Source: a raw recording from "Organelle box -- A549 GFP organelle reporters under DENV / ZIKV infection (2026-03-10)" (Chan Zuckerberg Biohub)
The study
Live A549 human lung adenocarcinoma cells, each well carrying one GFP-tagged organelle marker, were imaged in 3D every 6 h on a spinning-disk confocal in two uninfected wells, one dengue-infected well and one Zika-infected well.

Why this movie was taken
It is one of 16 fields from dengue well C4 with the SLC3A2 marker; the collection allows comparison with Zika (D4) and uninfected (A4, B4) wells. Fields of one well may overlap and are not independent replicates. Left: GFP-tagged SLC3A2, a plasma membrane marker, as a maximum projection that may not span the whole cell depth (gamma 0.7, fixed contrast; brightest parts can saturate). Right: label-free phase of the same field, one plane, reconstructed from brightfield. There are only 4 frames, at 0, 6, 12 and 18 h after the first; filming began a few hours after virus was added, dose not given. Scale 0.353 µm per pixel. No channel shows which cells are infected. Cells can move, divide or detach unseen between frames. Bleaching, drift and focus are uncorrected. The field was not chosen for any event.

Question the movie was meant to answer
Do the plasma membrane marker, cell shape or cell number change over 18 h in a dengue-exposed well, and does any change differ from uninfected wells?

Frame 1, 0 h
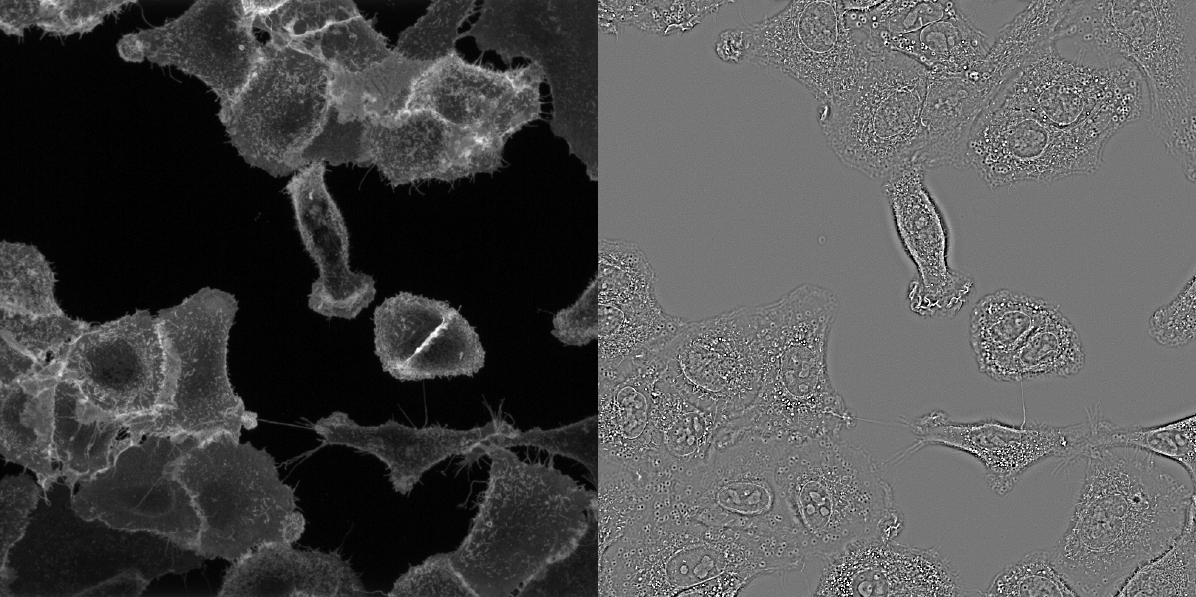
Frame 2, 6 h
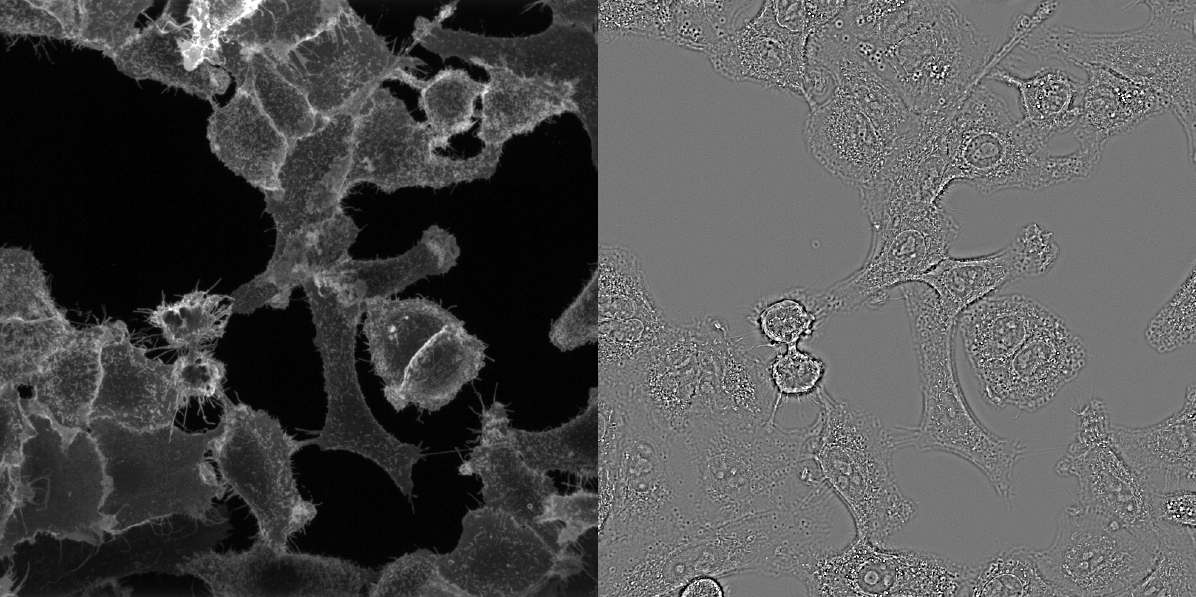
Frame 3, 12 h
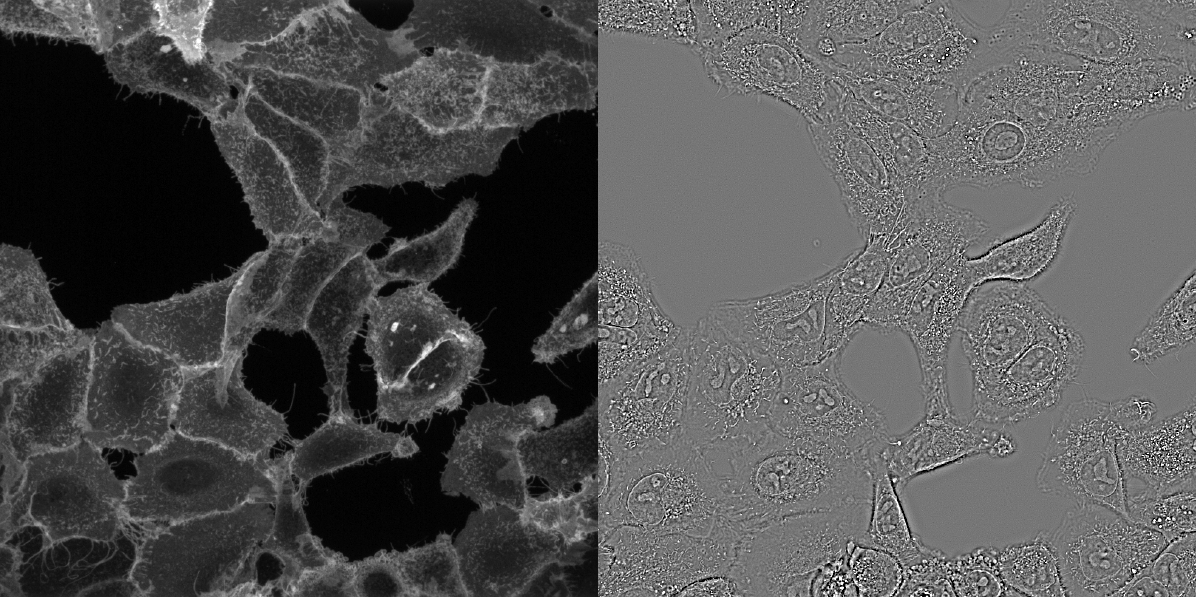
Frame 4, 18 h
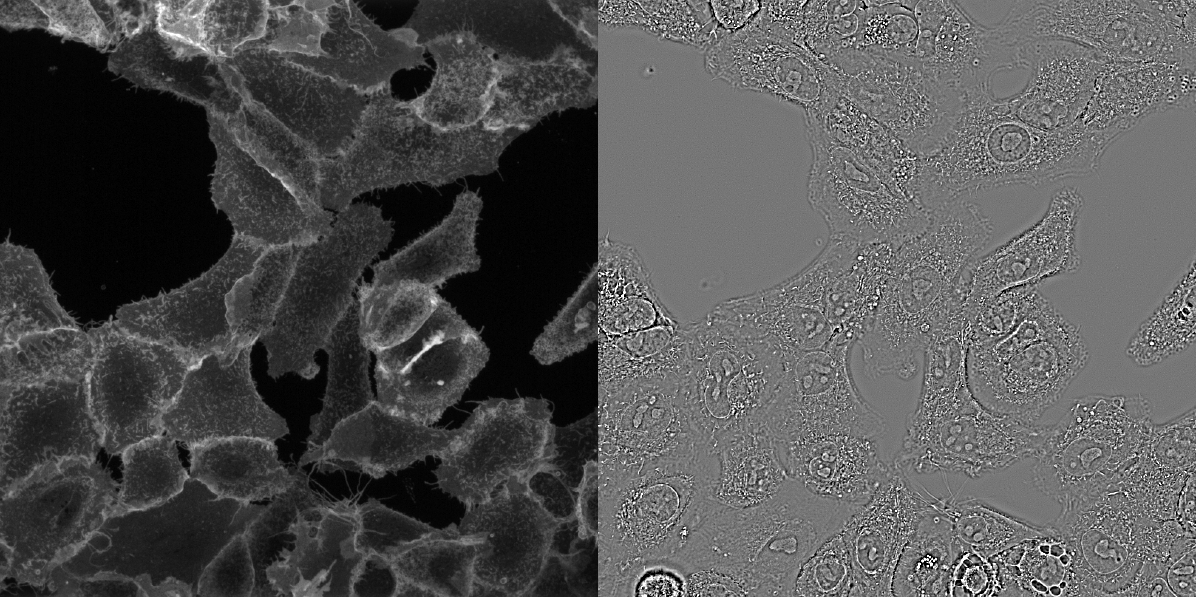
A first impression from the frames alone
Two adjoining cells fill with large clear vacuoles that lack an SLC3A2 rim. Seen: at 18 h phase shows packed clear vacuoles up to about 5 µm wide in two touching cells. These are absent from earlier frames, although a cell in the same area had rounded with bulges at 12 h. No evident SLC3A2 outline surrounds the vacuoles, which weakly disfavours fresh plasma-membrane-derived macropinosomes. From the comparison fields already recorded, similar cells occur in another dengue field and a Zika field, but none was seen in three uninfected fields. Swollen ER or late endosomes, osmotic stress, or early death could all produce this. A viral cause is inference, because no channel marks infection and the two cells may share a local stress.

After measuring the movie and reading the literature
Large clear vacuoles appear in some dengue-well cells
At 18 hours of filming a few cells in the dengue-exposed well, and probably in the Zika-exposed well, hold large watery bubbles that were not seen in three uninfected fields; most that could be tested lack a plasma-membrane-marker coat, but one cell has coated ones, and whether virus causes them is untested.

What cannot be tested here comes first: no channel shows infection or ER, there is one well per virus, and the z-stack is not available. Cause and membrane origin are therefore inference.

What is seen: at 18 h a flat cell at the lower edge of this dengue-well field holds a ring of clear, sharp-walled compartments around an intact nucleus, and the rounded cell at its left has a packed band. They are typically 3.7-3.8 µm wide and reach about 5 µm. None is seen there at 0, 6 or 12 h. A link to the bulging cells at 12 h cannot be made.

The pattern repeats. In shuffled 18 h tiles I scored clear vacuoles in 8 of 27 tiles from three virus-well fields and 0 of 27 from three uninfected fields; doubtful tiles make it 15 and 1. I recognised some tiles, and some Zika pockets may be gaps between cells. The uninfected fields do hold one lone dark body and one coarse-vesicled cell.

The lack of a plasma-membrane-marker rim is only partly general. It holds for 6 vacuoles of the flat cell (rim 0.89 of nearby cytoplasm) and 20 in the second dengue field (0.98), where small SLC3A2 rings score 1.08-1.52. It cannot be judged in the rounded cell, where the GFP is nearly black. It fails in a third cell at the right edge, where dark vacuoles largely coincide with bright SLC3A2-walled compartments already present at 12 h (1.12 and 1.37). That cell shows the assay can detect a coat at vacuole size, and also that endocytic vacuoles occur here.

Could processing have made this? The maximum projection can hide or dilute a rim and may miss cell height, so absence of a rim is weak evidence. Phase is a single reconstructed plane and gives halos at rounded cells. Neither explains separate walls inside a flat cell whose neighbours are sharp.

The best reading is virus-associated swelling of internal membranes, probably ER (about 45%), with swollen endosomes next (about 30%). The nearest paper I opened reviews ER-derived vacuoles in Zika infection; related ones show them in myoblasts and neural progenitors. Dengue vacuolates monocytes and triggers the unfolded protein response in A549. The primary Zika report was not readable. What remains new is modest: a dengue well, A549 cells, and mixed marker status of the walls. Claims extend to the six fields counted, not to dengue infection in general.

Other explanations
1. Swollen late endosomes, lysosomes or macropinosomes, with SLC3A2 lost from older ones: about 30%. For: the right-edge cell has SLC3A2-positive dark vacuoles growing from compartments already bright at 12 h. Against: no rim around the flat-cell and DENV_5 vacuoles. Two kinds of vacuole may coexist.
2. Stress of the well (inoculum, medium, local death) without a need for replication: about 15%. For: one well per virus and no mock detail in the record. Against: two virus wells versus two clean uninfected wells.
3. Sporadic vacuolation of A549: about 8%. For: one lone dark round body of about 2-3 µm in uninfected2_2 and a coarse-vesicled cell in uninfected1_14, the one doubtful control tile. Against: neither resembles packed vacuoles.
4. Optical artefact: about 2% for the flat cell, higher for the rounded cell (halo) and some Zika pockets (gaps between cells).

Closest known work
Nearest opened: PMC6971992 (review): Zika forms extensive ER-derived vacuoles leading to paraptosis-like death, seen by time-lapse and electron microscopy. Same: large cytoplasmic vacuoles in flavivirus-infected cells. Differs: Zika, infection proven. What is left as new is the dengue well, A549, and the SLC3A2 status of the walls.
Monel et al. 2017 EMBO J (PMC5470047): the primary report; tried, not readable, known only through the papers citing it.
PMC7508361 (opened): Zika myoblasts, strong vacuolation with ER membrane development at 48 h. Differs: virus, cell, time.
PMC9555206 (opened): Zika vacuoles in neural progenitors, reduced by heparin. Differs: virus, cell.
PMC8121593 (opened): dengue exposure vacuolates blood monocytes (82.5% versus 24.1% mock at 24 h), tied to TNF-alpha. Same virus; differs: phagocytes, fixed smears.
PMC2045667 (opened at matching passages; abstract): dengue triggers the unfolded protein response in A549; the word search found no vacuoles.
PMC9431523 (opened): Zika in A549, rounding from about 24 h; no vacuole text found.
PMC5583673 (opened): no text match for vacuoles.
PMC9267113 (abstract only): a drug gives methuosis vacuoles in A549 without virus.

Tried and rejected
Automatic count as a stand-alone score: 18 h totals 13, 15, 11 versus 3, 6, 1 uninfected (loose) and 11, 15, 6 versus 1, 2, 2 (strict). The uninfected hits on the contact sheet are mostly edges, halos and granules, with one lone dark body, and some virus-well hits are edges too. My first draft said all control hits were edges or granules; the lone dark body corrects that.
A Fisher test on tiles (p 0.004) was computed but is not relied on, because tiles are not independent.
Continuity with the 12 h bulging cells: not shown.
Rim test in the rounded cell: rejected, GFP nearly black.
A rim test with loose phase criteria mixed in granules and was replaced. In DENV_5 rim/inside is 1.11 because the vacuole interiors are darker, not because the rim exceeds the surroundings (0.98).
Universal lack of a rim: rejected by the right-edge cell.
Focus or drift: neighbouring cells in the same frame are sharp and lack vacuoles.

